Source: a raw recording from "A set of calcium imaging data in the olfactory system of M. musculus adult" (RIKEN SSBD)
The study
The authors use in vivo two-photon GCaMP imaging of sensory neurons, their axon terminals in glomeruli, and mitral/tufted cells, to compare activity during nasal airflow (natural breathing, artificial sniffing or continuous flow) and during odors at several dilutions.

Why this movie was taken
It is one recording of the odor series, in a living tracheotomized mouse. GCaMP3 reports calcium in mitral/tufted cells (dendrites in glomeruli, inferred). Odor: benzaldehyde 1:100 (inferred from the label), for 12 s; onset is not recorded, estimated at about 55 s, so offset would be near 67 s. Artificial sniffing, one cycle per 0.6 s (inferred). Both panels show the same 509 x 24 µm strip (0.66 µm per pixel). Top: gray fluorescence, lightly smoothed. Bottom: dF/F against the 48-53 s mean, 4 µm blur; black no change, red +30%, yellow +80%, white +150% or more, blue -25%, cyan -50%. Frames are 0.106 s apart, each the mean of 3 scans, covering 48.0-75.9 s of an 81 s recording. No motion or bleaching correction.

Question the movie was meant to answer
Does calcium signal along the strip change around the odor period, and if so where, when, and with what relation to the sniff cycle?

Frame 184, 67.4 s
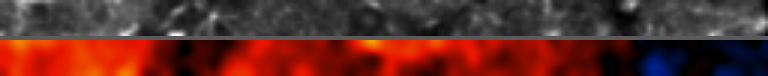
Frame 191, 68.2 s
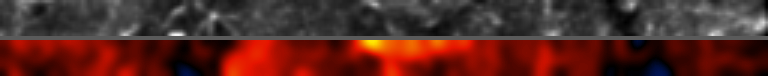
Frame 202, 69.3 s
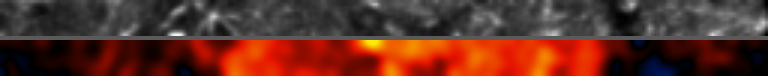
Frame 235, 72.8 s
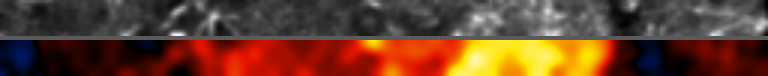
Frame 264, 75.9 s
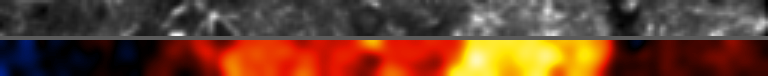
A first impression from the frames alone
The post-odor rebound builds in steps, exceeds the late odor response and holds for seconds without decay. Seen: during odor the zone's cycle mean declines from well above 150% to about 65% by 65.5 s. After offset it nearly empties, then climbs over several sniffs to about 80% and stays there from 72 s to the end. Simple washout should fall, not grow to a plateau above the last odor level. Inference: falling odorant may release receptors, synapses or mitral/tufted cells from adaptation, block or inhibition that limited output at high concentration, so lower drive gives more signal. Recurrent excitation within one glomerulus or slow return of odorant could also do it. Recurrence in the other three trials (summary) makes a chance burst unlikely.

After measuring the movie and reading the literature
Olfactory glomerulus brightens again after odor ends
In all four recordings of one spot in one mouse's smell-processing centre, the signal falls nearly to rest when a strong benzaldehyde odor seems to end, then rises again over about four seconds to roughly its late-odor level, pulsing at nearly the opposite moment of each artificial sniff.

The cause cannot be tested here: there is no odor trace, blank, dilution series or sensory-terminal movie. What follows separates what is seen from what is guessed.

In one mouse's olfactory bulb, a narrow strip crosses several glomerulus-like zones labelled in mitral/tufted cells. Benzaldehyde (1:100 by label) drives one zone hardest. Its signal falls through the exposure, collapses at the inferred offset, then returns. In the main movie it goes from 174% in the last full odor cycles to 27% at the trough and climbs over about six sniffs to 213%, still there when the file ends (gray panel; 70, 11 and 83-86% in colour). This occurs in 4 of 4 trials, all of one field in one animal.

Two parts of the first claim need narrowing. The plateau exceeds only the last two seconds or so of odor (ratios 1.42, 1.08, 1.31, 1.23); two seconds earlier the odor response is higher in 4 of 4 trials (0.78-0.93), and early odor is about twice the plateau. It holds on average, but one trial falls 13% per second at the end. The 'steps' are sniff ripples. The rebound is also not unique to this zone: zone B rises again in 4 of 4 trials.

The added finding is timing. All 36 of 36 rebound windows peak more than 90 degrees from the sniff clock, and all 32 of 32 late-odor windows within it. Compared with the left zone in the same windows, the zone switches from leading by 32-67 to lagging by 142-171 degrees. Motion, control-frequency and sub-block tests do not explain it, and frame averaging can blur but not create it.

Monotonic washout acting on an unchanged circuit cannot do this; that part of the first inference stands (reasoning, not a test). I favour recovery of a limited glomerulus while faint odorant lingers: sniff-locking, silence of A and R, and late timing creeping earlier as the signal grows fit. Against it, ripple is about half that of late odor at matched brightness, and B rebounds almost without ripple, which favours tonic circuit activity cut by airflow-linked inhibition; yet during the rise the relative ripple matches mid-odor. A repeatable weak leak is not excluded.

OFF responses are known; the nearest opened paper reports them in 2% of glomerular regions. Left as new in the passages read is a slow, held, phase-shifted rebound in a strong ON zone. The probable source paper was not readable and may show it.

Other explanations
(1) Circuit rebound or sustained recurrent/feedback excitation, cut each sniff by airflow-linked inhibition (about 28%). For: shallow plateau ripple; near-antiphase to zone A; B raised almost without ripple. Against: nothing here isolates a bulbar source. Untested.
(2) Odor-delivery after-event (leak, valve rebound, weak second dose) alike in every trial (about 17%). For: constancy in 4 of 4 trials; no stimulus trace. Against: A and R, odor-responsive, stay at baseline, so a full second dose is excluded; a weak one is not, and it would give a similar picture to the best explanation.
(3) A metabolite, contaminant or release from antagonism in the odor tail (about 7%). For: slow build. Against: rebound map resembles late-odor map (r 0.86-0.90, trials 7-9), weak evidence.
(4) Artefact of motion, focus, bleaching, saturation, averaging or display (about 2%). Against: see tried_and_rejected.
(5) Light from a cell outside the strip (about 1%). Against: zone-wide rebound with uniform phase.

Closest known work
PMC3578271 (passages opened), nearest: juxtaglomerular two-photon imaging; OFF responses in 3% of responding cells and 2% of 91 glomerular regions, locked to offset across durations. Same: calcium rise after odor offset. Differs: described as transient, and shown in a cell other than the ON cell; left as new here: a strong ON zone that rebounds slowly, holds for seconds and changes sniff phase.
PMC6397952 (passages opened): some mitral/tufted cells signal concentration decrements within a sniff. Differs: single-sniff spiking, no seconds-long plateau.
PMC8474650 (passages opened): mitral/tufted output adapts more than receptor input. Same: decline during odor. Differs: no rebound in passages read.
PMC4585128 (passages; abstract): habituation after 30 s odor, tested with new pulses; no spontaneous re-rise in the passages seen.
PMC3610170 (passages opened): offset can seem to evoke responses through sniff bursts in awake mice. Differs: artificial sniffing here stays near 1.67 Hz.
PMC5719977, PMC13646270, PMC5613225, PMC8578712, PMC6597857, PMC5890244, PMC3027679, PMC8369031 (keyword passages only): no matching rebound found; not full readings.

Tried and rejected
Motion: sniff-locked landmark shift at most 0.05 displayed px in the rebound; landmark offset 0.35-0.65 px then, 1.25-1.8 px in odor. Noise: control frequencies. Global brightness: A and R near baseline. Clock slip: A's phase changes -3 to +16 deg. Extrapolating one frequency over 20 s is fragile (the difference is 107-203 deg for 1.660-1.676 Hz), but the same-window Z-A comparison needs no extrapolation and keeps the flip.
Averaging and excerpting: 0.106 s frames (3 scans) sample each 0.6 s sniff about 5.7 times, enough for this phase; they blur it but cannot create a rebound that is also in raw gray values (0.11 to 0.35-0.37). Baseline choice scales percentages, not dF ratios. The 75.9 s cut hides when it ends. The two panels share raw data and are not independent.
Full second dose: A and R silent. Carry-over: pre-odor raw Z 0.106-0.115, but trial interval and equal contrast between files are unknown.
Unexplained: a small flip also in C and R; light spread does not easily explain R, because ripple nearly vanishes at x 608-640.

